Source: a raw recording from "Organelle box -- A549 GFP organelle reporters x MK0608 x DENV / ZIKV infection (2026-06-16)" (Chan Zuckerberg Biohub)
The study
Live A549 human lung adenocarcinoma cells, each well carrying one GFP organelle marker and one mCherry virus reporter, are left uninfected or infected with dengue (DENV) or Zika virus (ZIKV), with MK-0608 (an inhibitor of viral genome replication) or DMSO vehicle, and imaged in 3D on a spinning-disk confocal.

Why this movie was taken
It is one of 16 fields from well C3, dengue with DMSO; companion fields are uninfected or drug-treated. Fields may overlap and are not independent replicates. Top left: GFP-G3BP1, a stress granule marker, as a maximum projection that may not span the cells' depth. Top right: label-free phase, one plane. Bottom left: mCherry pAL40, a DENV infection sensor; from general knowledge, not the record, such sensors are anchored in the endoplasmic reticulum and move into the nucleus once cut by the viral protease. Bottom right: merge, GFP green, mCherry magenta. Four frames, at 0, 6, 12 and 18 h after the first; filming began a few hours after virus was added, dose not given. 0.353 µm per pixel. Contrast is fixed, gamma 0.7, and bright parts can saturate; bleaching, drift and focus are uncorrected. Cells can move, divide or detach unseen between frames.

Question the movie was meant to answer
How do G3BP1 and sensor distribution, and the cells themselves, compare over 18 h in a dengue-infected, vehicle-treated well?

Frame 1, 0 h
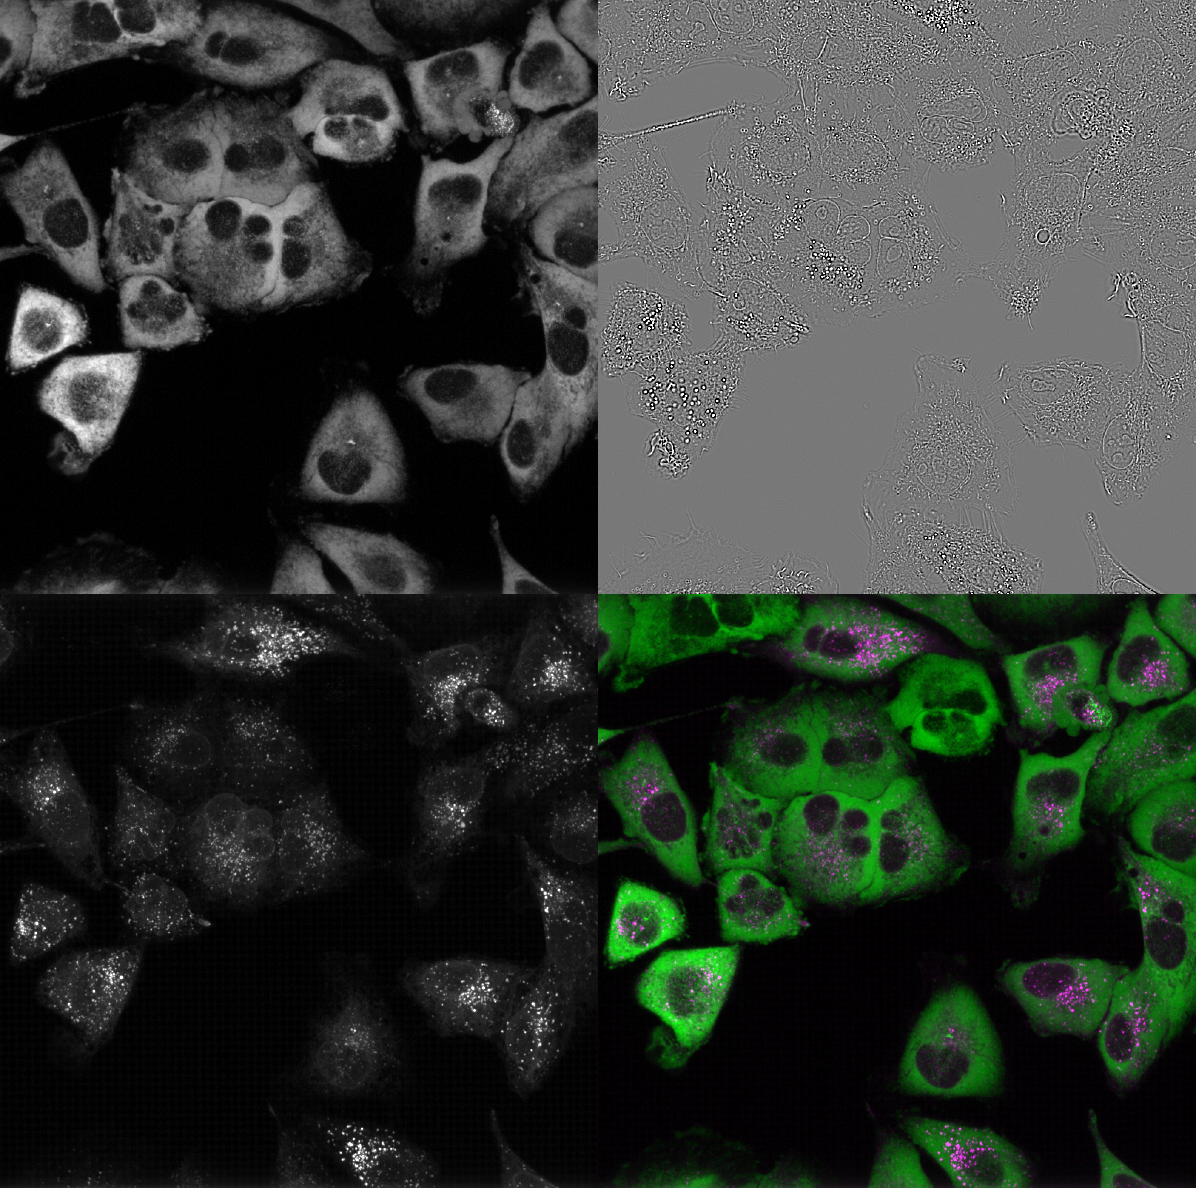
These A549 lung epithelial cells are the host for dengue, whose positive-strand RNA genome is translated and copied at endoplasmic reticulum membranes; DMSO leaves that replication unblocked. G3BP1 is an RNA-binding protein that normally stays dispersed in the cytosol. When stress stalls translation, it condenses with released mRNAs into stress granules, a response that flaviviruses are known from other work to dampen. The sensor should stay on ER membranes until viral protease cuts it and its mCherry part enters the nucleus. Together they ask whether infected cells make protease, mount a stress response or become damaged.

At this first time point neither response is evident in the spread cells. GFP-G3BP1 fills their cytoplasm smoothly and is largely excluded from nuclei, at levels that differ between cells; the lone bright speck beside or over some nuclei is not the scattered set of granules expected under stress. The exception is one small, rounded, blebbing cell at the upper right, packed with bright G3BP1 specks on one side of its nucleus. It looks to be dying, so these may be aggregates, and nothing links them to dengue. Sensor nuclei remain dim, so protease activity is not yet detectable, though infection may have begun. The sensor forms a faint cytoplasmic haze with nuclear rims, as expected on ER, plus brighter perinuclear puncta that are probably mCherry accumulated in lysosomes or aggregates. Several cells have lobed or multiple nuclei and some are packed with refractile vesicles or droplets, variation that cannot be assigned to dengue this early.

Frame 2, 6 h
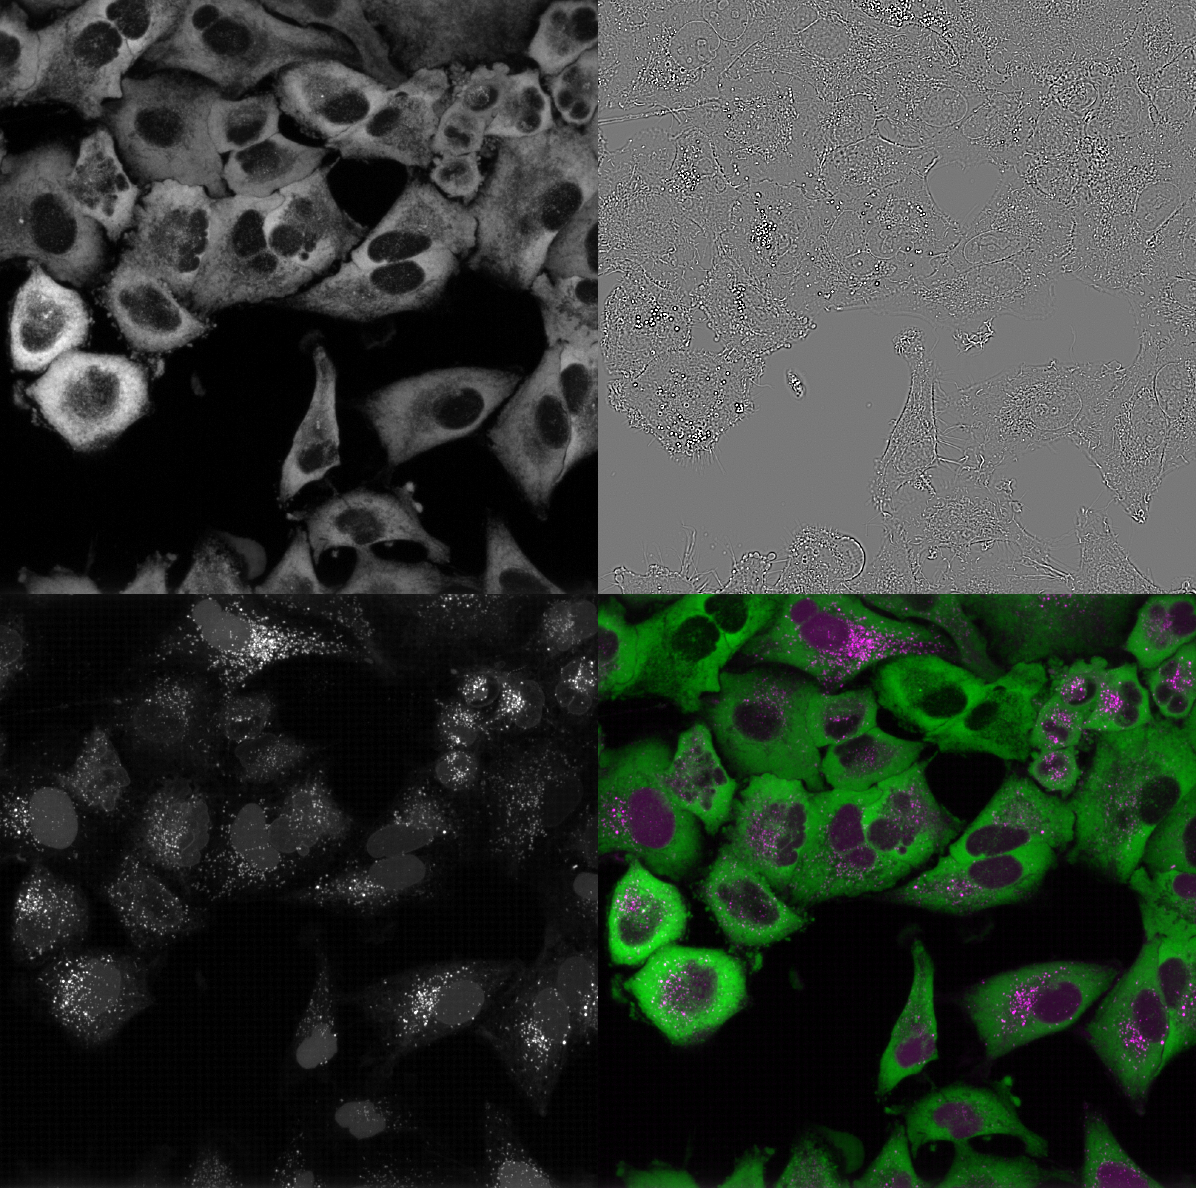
Dengue has probably moved into active viral protein production: in many cells the sensor now fills the nucleus evenly, where nuclei were dim at 0 h. This fits viral protease, made at the ER, cutting the sensor and freeing its mCherry part for nuclear import; a similar ER-anchored reporter starts entering the nucleus about 8 h after dengue infection (PMC9640912). Uninfected companion fields show no comparable filling at this time and MK-0608-treated dengue fields show little, so much of this protease probably comes from newly copied genomes rather than the incoming one alone. The response varies from cell to cell. Some nuclei are strongly filled, others weakly or hardly at all, probably because cells differ in when they were infected, how fast the virus replicates or how much sensor they carry. In the binucleate cell at the upper edge both nuclei fill, as expected if they share one cytoplasm. The perinuclear puncta persist, so they are probably not the main cleavable pool.

G3BP1 stays dispersed even in sensor-positive cells, so protease activity appears without visible stress granules, though transient ones could be missed between frames. Most sensor-positive cells remain spread and attached. A cluster of small, rounded, blebbing cells at the upper right lacks clear nuclear filling, so its damage cannot be tied to dengue.

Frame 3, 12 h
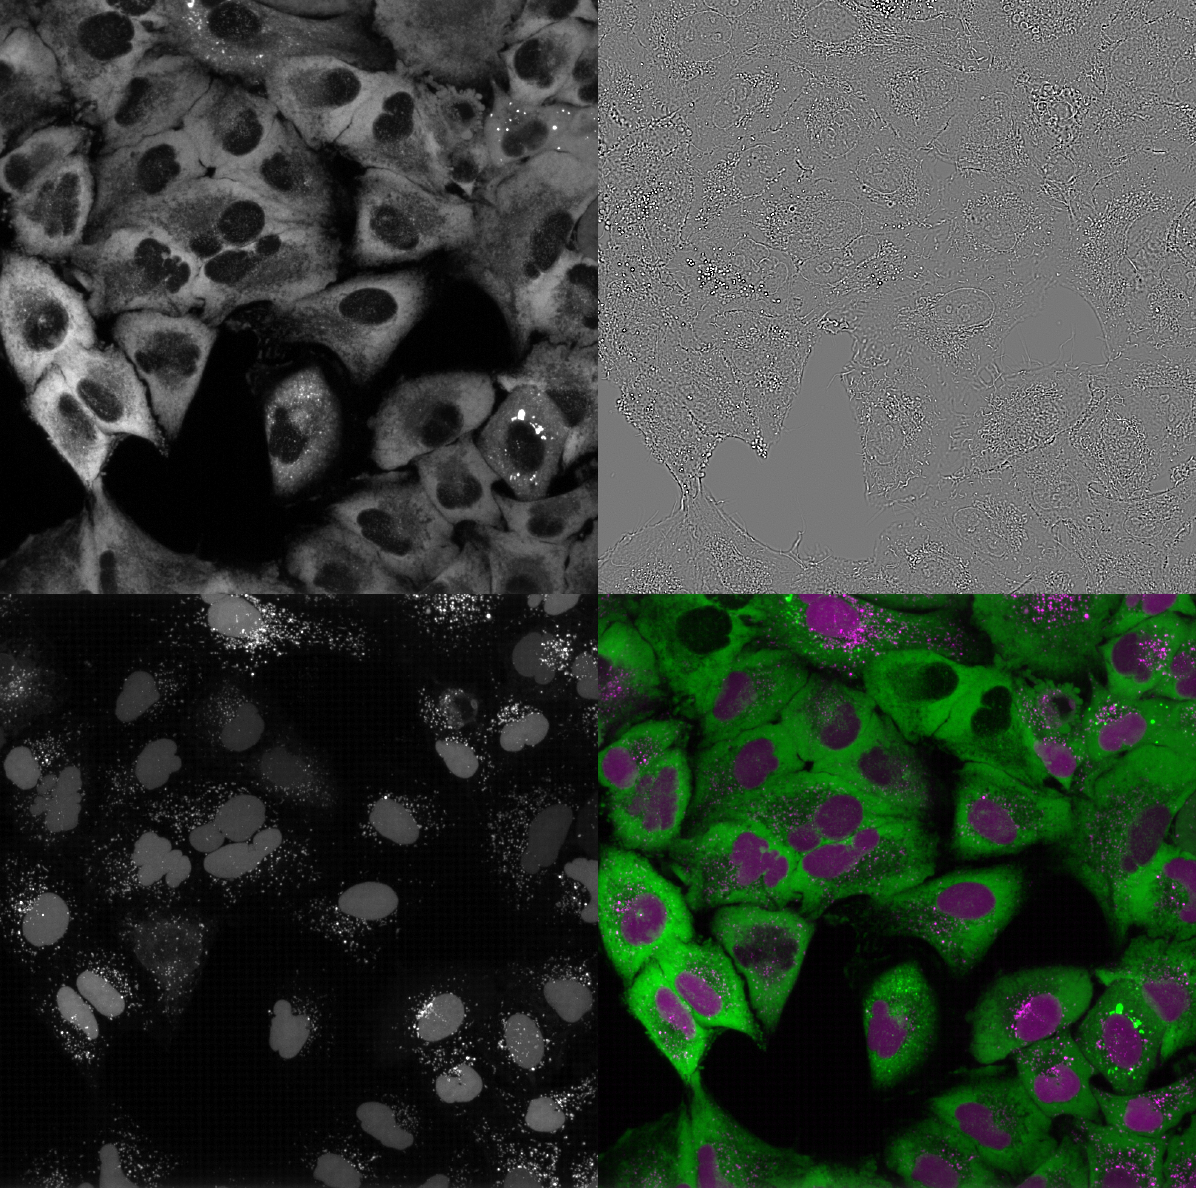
Dengue protease activity has probably spread through most of this population: the sensor now fills nearly every nucleus in cells that carry readable sensor, generally more strongly than at 6 h, including all the nuclear lobes of the large multinucleate cells. As nuclei fill, the faint cytoplasmic haze and nuclear rims disappear from most cells, leaving only puncta outside the nucleus. The haze holds steady in uninfected companion fields, so its loss here fits cleavage emptying the ER pool, not bleaching. Cleaved mCherry probably keeps accumulating in cells infected early, while others cross the detection threshold later. A cell left of centre still has cytoplasmic haze around a slightly darker nucleus, as expected if it is little cleaved. Two neighbours near the top show almost no sensor at all, so their dark nuclei cannot be read as uninfected.

G3BP1 has now condensed in a few sensor-positive cells, most strikingly as large clumps around one nucleus at the lower right, with scattered round foci or finer specks in about three others. These are probably stress granules, though GFP-G3BP1 aggregates are possible. Most sensor-positive cells keep G3BP1 dispersed, consistent with viral dampening, or with granules forming only briefly between frames. Most cells remain spread, so protease activity has not yet brought widespread cell loss.

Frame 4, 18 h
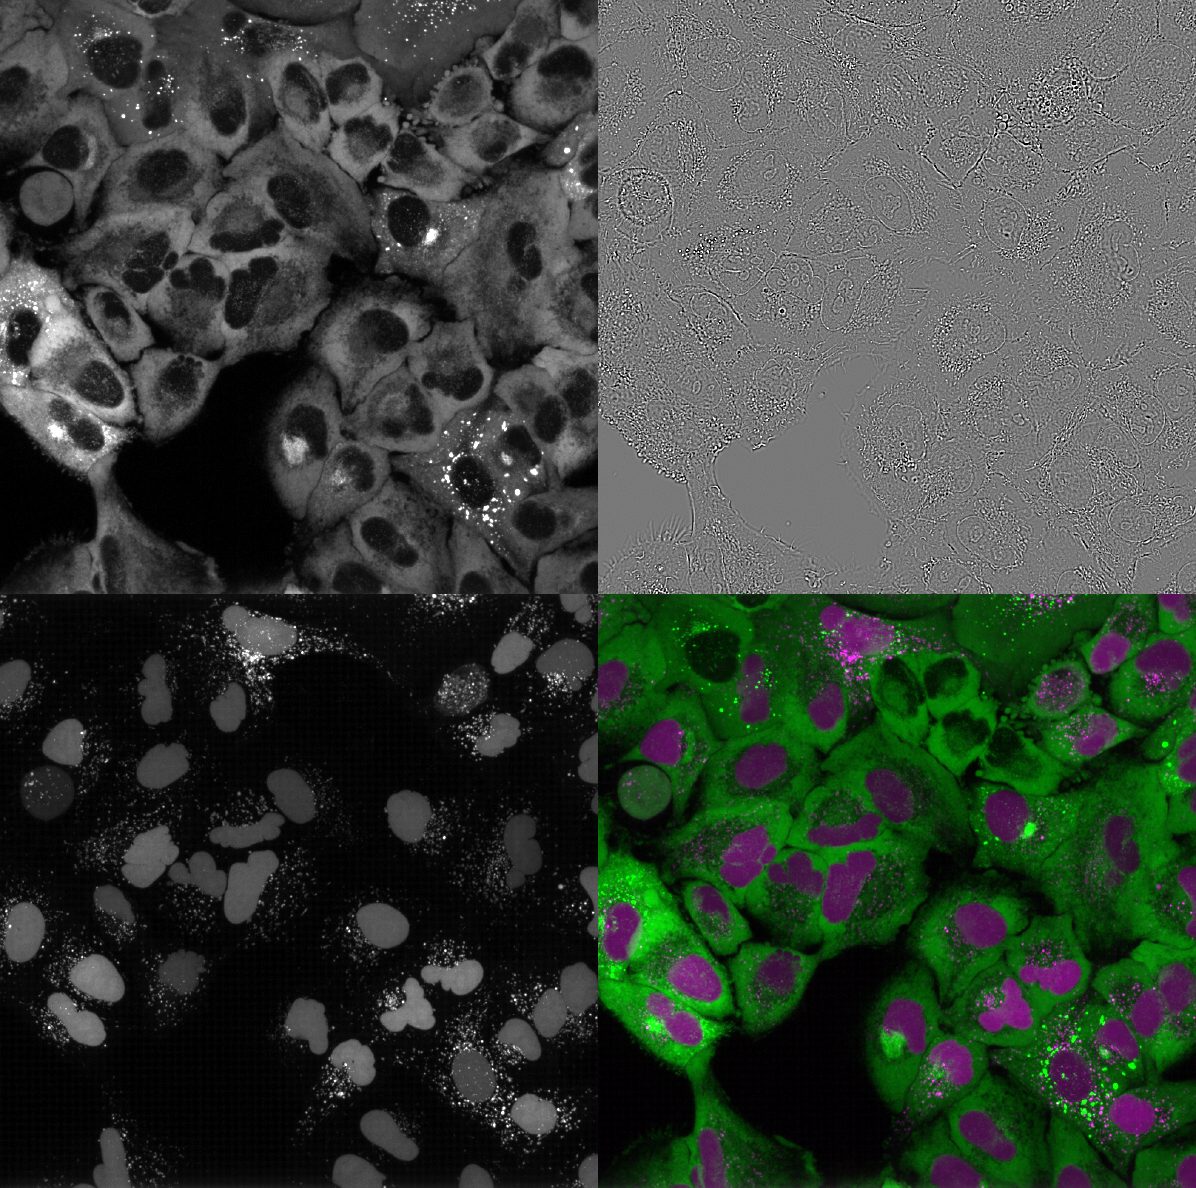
More cells are now condensing G3BP1, so stress granule assembly is probably escaping suppression in a growing minority, while protease activity remains widespread. About four cells held foci or specks at 12 h and roughly a dozen hold foci or patches now, with about four times as many bright foci in the field. Foci surround the nucleus in a lower-right cell, fill the brightest cell at the left edge and are scattered through a very large cell at the upper edge whose nucleus lies out of view. Other cells hold a fluffy patch against the nucleus, often in an indentation, including what is probably the cell beside the remaining gap that was finely speckled at 12 h. These patches look less like classic granules: G3BP1 may be gathering with viral RNA or membranes, or in an aggresome-like deposit.

The cell that retained its sensor at 12 h now has a weakly filled nucleus and has lost its cytoplasmic haze, as expected for later cleavage. Granules also appear in a sensor-poor cell near the top, whose infection is unreadable. The two sensor-poor neighbours have probably divided, leaving four small cells with smooth G3BP1. One rounded cell on the left has G3BP1 and sensor spread evenly throughout, with no nuclear exclusion, fitting mitosis or death, but most cells remain attached.

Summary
Dengue translates its genome at ER membranes. The viral protease made there should cut the ER-anchored sensor and release mCherry into the nucleus. G3BP1 can condense with stalled mRNAs into stress granules, a response flaviviruses are known to dampen. At 0 h sensor nuclei were dim, with cytoplasmic haze, faint rims and brighter puncta, and G3BP1 was dispersed except in one rounded, blebbing cell. By 6 h the sensor filled many nuclei to varying degrees while G3BP1 stayed dispersed. By 12 h nearly all readable nuclei were filled, generally more strongly, the cytoplasmic haze had largely gone, and a few cells held G3BP1 foci, including large clumps around one lower-right nucleus. By 18 h nuclear sensor remained widespread, and roughly a dozen cells held foci or fluffy patches against the nucleus. The most likely sequence is protease activity first and G3BP1 condensation later, in a minority of cells. Most cells stayed spread, and cells came to cover about 84% of the field from 50%, so any damage had not yet caused widespread cell loss.

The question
The movie answers this well for the sensor and partly for G3BP1. Comparing 0, 6 and 12 h shows clearly that the sensor shifts from cytoplasm and faint rims to filled nuclei, although puncta persist. The 12 and 18 h frames show G3BP1 condensing in a minority, while most sensor-positive cells keep it dispersed. Cells remain mostly attached and become more crowded, with a few rounded or blebbing. Companion fields strengthen the link to dengue: in two uninfected DMSO fields nuclei stay unfilled and the cytoplasmic haze persists for 18 h, so simple sensor leakage is unlikely. Those fields also lack widespread G3BP1 foci, while another field of this well gains them. The G3BP1 link is weaker than the sensor link, because GFP-G3BP1 aggregation remains possible and occasional granular cells occur with drug, one before its nucleus filled. Each condition is one well, six-hour gaps hide transient granules and prevent reliable tracking, and sensor-poor cells cannot be scored for infection.

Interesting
First, several sensor-positive cells at 18 h hold a fluffy G3BP1 patch in or beside a nuclear indentation, unlike scattered granules. It could be a viral replication region or an aggresome-like deposit. The patches are clear, their identity is not. Staining for dsRNA, NS3, TIA1 and vimentin, plus a cycloheximide test for granule dissolution, would separate these.

Second, cells with similarly filled nuclei differ sharply in G3BP1, and foci also appear in a sensor-poor cell. Condensation may depend on PKR activation or reporter level rather than protease activity alone. In dengue-infected Huh7 cells PKR was phosphorylated without eIF2α phosphorylation or stress granules, although the same authors had earlier seen a few oscillating granules (PMC5225315), so A549 cells may differ or granules may come and go. Confidence is moderate. Frequent single-cell imaging, then staining for phospho-eIF2α and viral RNA, with PKR knockout, would test it.

Third, MK-0608 appears to delay rather than abolish the sensor response. In two treated dengue fields few nuclei fill by 6 h, but about half do by 18 h, while bright G3BP1 foci are absent from one field and confined to a few cells in the other. Condensation may therefore need more viral RNA, or longer infection, than sensor cleavage does. Confidence is low to moderate, from one treated well. Longer imaging with viral RNA measured in the same cells would test it. By contrast, refractile droplets that thin out in the bright left-hand cells also become sparser in uninfected fields, so their loss cannot be credited to dengue.

